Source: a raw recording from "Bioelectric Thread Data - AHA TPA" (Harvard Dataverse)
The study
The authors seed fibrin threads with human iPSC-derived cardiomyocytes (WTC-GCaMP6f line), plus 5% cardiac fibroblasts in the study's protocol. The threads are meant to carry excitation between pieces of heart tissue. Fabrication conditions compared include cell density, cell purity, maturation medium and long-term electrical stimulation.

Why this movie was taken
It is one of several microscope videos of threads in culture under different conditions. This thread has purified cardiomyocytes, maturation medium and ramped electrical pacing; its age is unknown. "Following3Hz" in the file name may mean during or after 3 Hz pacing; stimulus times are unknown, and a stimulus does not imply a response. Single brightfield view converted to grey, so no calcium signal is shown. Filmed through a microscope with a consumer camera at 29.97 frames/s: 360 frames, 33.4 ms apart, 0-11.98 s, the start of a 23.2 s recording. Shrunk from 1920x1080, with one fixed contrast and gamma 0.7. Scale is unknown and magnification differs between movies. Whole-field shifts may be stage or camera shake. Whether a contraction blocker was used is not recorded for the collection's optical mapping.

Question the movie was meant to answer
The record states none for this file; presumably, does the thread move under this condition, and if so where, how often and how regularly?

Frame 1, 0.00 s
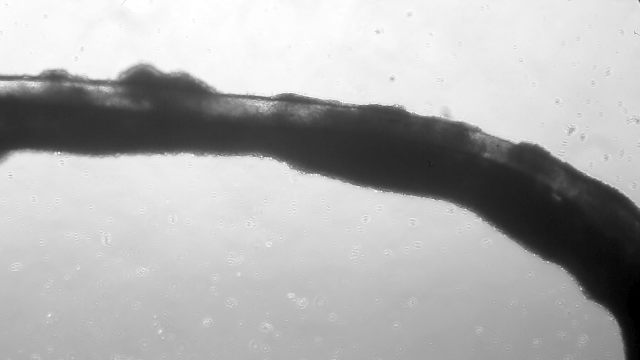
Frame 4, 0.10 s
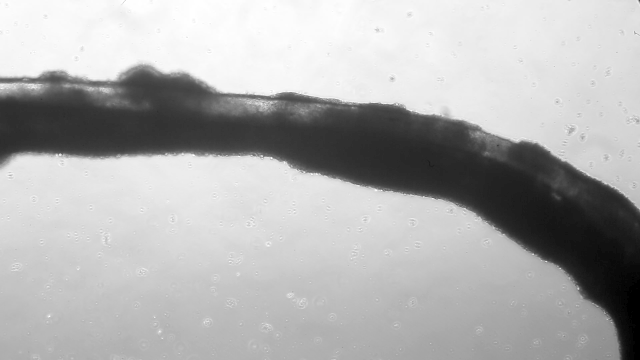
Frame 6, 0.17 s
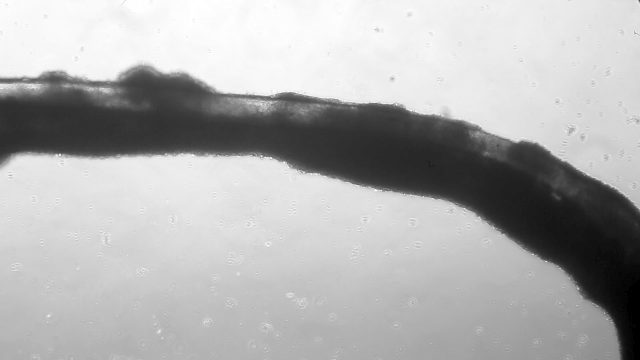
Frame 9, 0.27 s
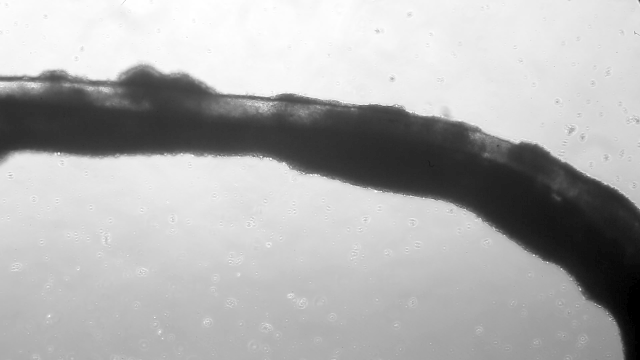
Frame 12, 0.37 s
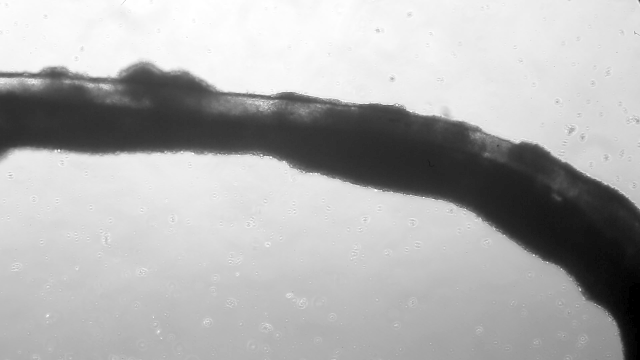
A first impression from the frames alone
Stable two-beat alternation confined mainly to one part of the thread. In the kymograph, 17 large rises of the straight end alternate with 16 small ones for 12 s, without a missed, swapped or extra beat. Large and small peaks are evenly spaced, so size alternates while timing does not. The earlier notes measured nearly equal limb strokes (about 10% difference). Established: cardiac tissue beating near its recovery limit can show calcium or mechanical alternans, and heterogeneous tissue can show local 2:1 block. Inference: one segment, possibly outside the field, answers only every second excitation or recovers incompletely. That would be a defect in a conduction bridge that a simple beat count would miss.

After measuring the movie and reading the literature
Heart-muscle thread alternates big and small beats
In one 12 s movie, a lab-grown heart-muscle thread beats 2.8 times a second and every second beat moves it differently; the alternation is found along almost the whole visible thread rather than in one part, and its cause is untested.

A fibrin thread carrying human cardiomyocytes beats 33 times in 12 s, and its left end lifts by a large and a small amount in strict turn. Why is untested: that needs calcium or voltage maps, the stimulus trace, a rate change and a view of both ends, and none is available.

The alternation itself is real in this one movie. The half-rate component stands clear of its neighbours at 39 of 40 outline stations, which are mechanically coupled, and 29 of 38 scorable stations alternate in both stroke directions. Left-end upstrokes are 6.67±0.13 and 4.75±0.23 px. The half rate is locked to the beat (1.397 and 2.797 Hz) and does not grow or fade. Background specks are essentially still, and the edge threshold hardly matters.

The first reader's boundaries fail. The alternation is relatively strongest on the straight part but not confined to it: its size relative to the beat is 0.48 at the far left, 0.92 at lower x=200, 0.24 at upper x=520 and 0.30-0.57 on the limb. The limb looked regular because outward strokes were compared (5.72 and 5.19 px); inward strokes are 6.71 and 4.34 px. Timing alternates too, depending on the landmark: left-end upstrokes are 0.376 and 0.339 s apart, limb peaks 0.384 and 0.330 s. Against this, left-end peaks and limb outward strokes are near evenly spaced. In a bending, coupled thread seen in projection, neither peak size nor peak time maps contraction.

What moves? Two motions of similar size hold 98% of the variance. The alternating part is close to one motion, 92% of it translation and rotation of the visible thread, against 50% for the common beat. This speaks against placing the source in view. No station is shown to contract only every second beat; the two inner-bend stations ruled by the half rate are where normal beat motion nearly vanishes. Local thickness is uninformative, and waveform shape does not separate weakened from skipped beats.

The rate is 2.80 Hz, not 3.0, so one-to-one following of a true 3 Hz train is unlikely (inference).

The likeliest account is mechanical alternans near the tissue's recovery limit (about 50%), with a half-rate segment out of view or a long-short drive as live rivals. Four sister threads without recorded stimulation beat slowly, so none tests this.

The record does not mention alternation and no paper was found. The nearest opened paper shows drug-induced alternation in human iPSC sheets at 1.5 Hz or slower. What is left as new is one thread, at 2.8 Hz, with displacement alternation mapped along it.

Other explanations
1. A segment, probably out of view, in 2:1 block or contracting at 1.4 Hz, about 22%. For: near-rigid, near-single-mode alternating motion, tiny third harmonic. Against: 0 of 40 stations is shown to contract only every second beat. The 1.4 Hz part dominates strongly at lower (520,244) and (552,263), but the 2.8 Hz normal motion nearly vanishes there, so they are geometric nodes.
2. Alternating drive (stimulator, paired ectopic beats or re-entry), about 17%. For: upstroke intervals alternate by 37 ms at the left end; cycle-length oscillation can cause alternans. Against: limb outward strokes are evenly timed, 0.358/0.357 s. Untested without the stimulus trace. The rate, 2.80 not 3.0 Hz, speaks against 1:1 following of a true 3 Hz train.
3. Geometry or passive subharmonic swing with equal contractions, about 9%. For: near-sinusoidal, mostly rigid alternating mode. Against: heavy damping expected in liquid (inference), and equal 2.8 Hz contractions need a nonlinearity to give a half rate.
4. Camera, sampling, tracking or excerpting artefact, below 2%.

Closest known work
Nearest: PMC11666346 (opened, passages): hiPSC cardiac cell sheets alternate large and small contractions and calcium under isoproterenol, spontaneous or paced at 1.5 Hz; small/large ratio 0.71 when spontaneous. Same: stable two-beat alternation in human iPSC tissue. Differs: drug-induced, 1.5 Hz or slower, whole-sheet force, calcium measured. Left as new: only an undrugged-as-recorded thread at 2.8 Hz with displacement alternation mapped along it, in one movie.
PMC3390356 (opened, passages): cycle-length oscillation causes concordant or discordant alternans in models, rat monolayers and guinea pig hearts. Same: two-beat alternation tied to timing. Differs: electrical and calcium maps, other species.
PMC6004416 (opened, passages): hPS-CM on fibrin microthreads contract at about 0.8-1.0 Hz. Same: preparation. Differs: no alternation in the passages read.
PMC13402417 (opened, passages): engineered tissue, maturation medium and 2-6 Hz ramped stimulation. Same: culture idea. Differs: no alternans passage returned.
PMC3877395, PMC5655020 (abstracts only): spatially discordant alternans in a model and rabbit hearts.

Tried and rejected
Camera or stage shake: background specks essentially still. Repeated frames: none. Edge-threshold effect: ratios stable. Unlocked rhythms: ratio 2.002. Settling transient: no trend across the 12 s; the remaining 11 s of the recording was not available, so later change is unknown. Local thickening: small and inconsistent. Local strain from corner features: poorly conditioned, neighbours disagree in x, not used. Harmonic shape to separate gain alternans from 2:1 block: not decisive. One source for all motion: rejected, two modes of similar size (56% and 43%) are needed. Projection: a two-dimensional view of a curved thread can change the apparent gradient and which stroke alternates; it cannot by itself create an exact half-rate component (inference).

